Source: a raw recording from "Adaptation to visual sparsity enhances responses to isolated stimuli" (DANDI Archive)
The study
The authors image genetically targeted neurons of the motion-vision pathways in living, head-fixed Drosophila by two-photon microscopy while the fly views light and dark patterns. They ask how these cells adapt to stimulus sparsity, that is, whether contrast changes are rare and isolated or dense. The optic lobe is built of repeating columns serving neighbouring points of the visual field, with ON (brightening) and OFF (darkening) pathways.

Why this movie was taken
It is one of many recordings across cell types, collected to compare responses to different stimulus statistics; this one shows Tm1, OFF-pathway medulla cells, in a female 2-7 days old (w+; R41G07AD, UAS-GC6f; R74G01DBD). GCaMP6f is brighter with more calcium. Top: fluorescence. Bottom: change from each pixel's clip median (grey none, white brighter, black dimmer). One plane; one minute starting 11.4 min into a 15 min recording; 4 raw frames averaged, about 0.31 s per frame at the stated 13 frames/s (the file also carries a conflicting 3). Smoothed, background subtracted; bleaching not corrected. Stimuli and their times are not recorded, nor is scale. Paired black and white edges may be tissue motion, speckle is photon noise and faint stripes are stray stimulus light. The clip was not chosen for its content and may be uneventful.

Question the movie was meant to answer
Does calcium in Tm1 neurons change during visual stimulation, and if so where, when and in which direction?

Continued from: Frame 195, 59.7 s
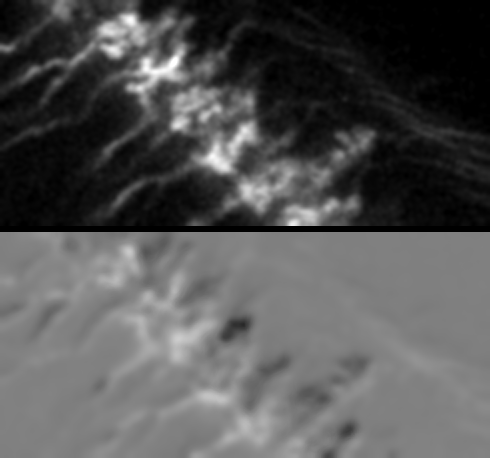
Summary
Tm1 cells, one per column, carry OFF signals from the lamina to T5. From other work, L2 is a major input, local darkening raises Tm1 calcium, and bright bars leave it unchanged (PMC4496578, PMC8371135). Stimulus causes below are inferred.

Here calcium fell across nearly all columns from about 2.5 s to a trough at 4.6 s, where middle and lower arbors kept only 10–20% of their median, then recovered unevenly from 4.9 to 6.5 s. It was modulated around a higher level until about 35 s. Brief dips crossed the array in order, reaching the lower columns first and the upper ones about 0.3 s later (15.7–16.0 s, 34.2–34.5 s). A broad rise at 33.8 s gave way to a second deep trough at 37.2 s, refilling in steps to 40.3 s. From then on the order was reversed, with upper columns leading lower ones by about 0.3 s. Smaller changes followed, including a broad gain between 52.6 and 55.4–57.8 s.

The tissue left its usual plane around 16–20.3 s and, from about 42 s, settled in a displaced position. The bright bases and dark outer parts at 59.7 s mainly reflect that.

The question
Partly. Tm1 calcium clearly changes in both directions. The best evidence is the two array-wide falls (2.5–4.6 s and 35.7–37.2 s), in which arbors, neurites and swellings dimmed together while knots largely kept their shapes, and the refilling after each. Column-specific timing is also well supported: the delay grows smoothly along the band, was absent in the two other Tm1 recordings compared, and changes sign after the second trough, which neither scanning nor tissue movement would readily produce. Distances from the median at 16–20.3 s and after 42 s are weak. Without stimulus times, the movie cannot show that vision caused any change, that darkening raised calcium, or how Tm1 adapts to sparsity.

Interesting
1. Calcium changes travelled across neighbouring columns in one order before the second trough and in the opposite order after it. A moving pattern that reversed direction would do this, and the two troughs, about 33 s apart, could be pauses between presentations. I am confident of the order and its reversal, moderately of the cause. Align to stimulus logs and map each cell's receptive field.

2. The array twice drained well below its median. Another fly's Tm1 cells sat at a low level for about 22 s with only small brief rises, so the troughs may be the quiet baseline and the usual level may reflect ongoing drive. I am confident of the falls but unsure of the cause. Compare long grey, bright and dense epochs, with L2 silenced or intact.

3. The tuft at the upper end and its neurites kept most signal in both troughs (nearly 40% and just over half). Expression alone cannot explain a larger fraction; residual calcium or input, or out-of-plane light, could. Confidence is moderate. Co-express a calcium-insensitive red protein and image volumes.

4. Neurites followed particular neighbouring arbors and not distant ones, suggesting that calcium signals spread along each cell rather than staying in one arbor layer. Confidence is moderate, since many neurites cannot be traced to their arbors. Label single Tm1 cells and compare voltage and calcium in each compartment.

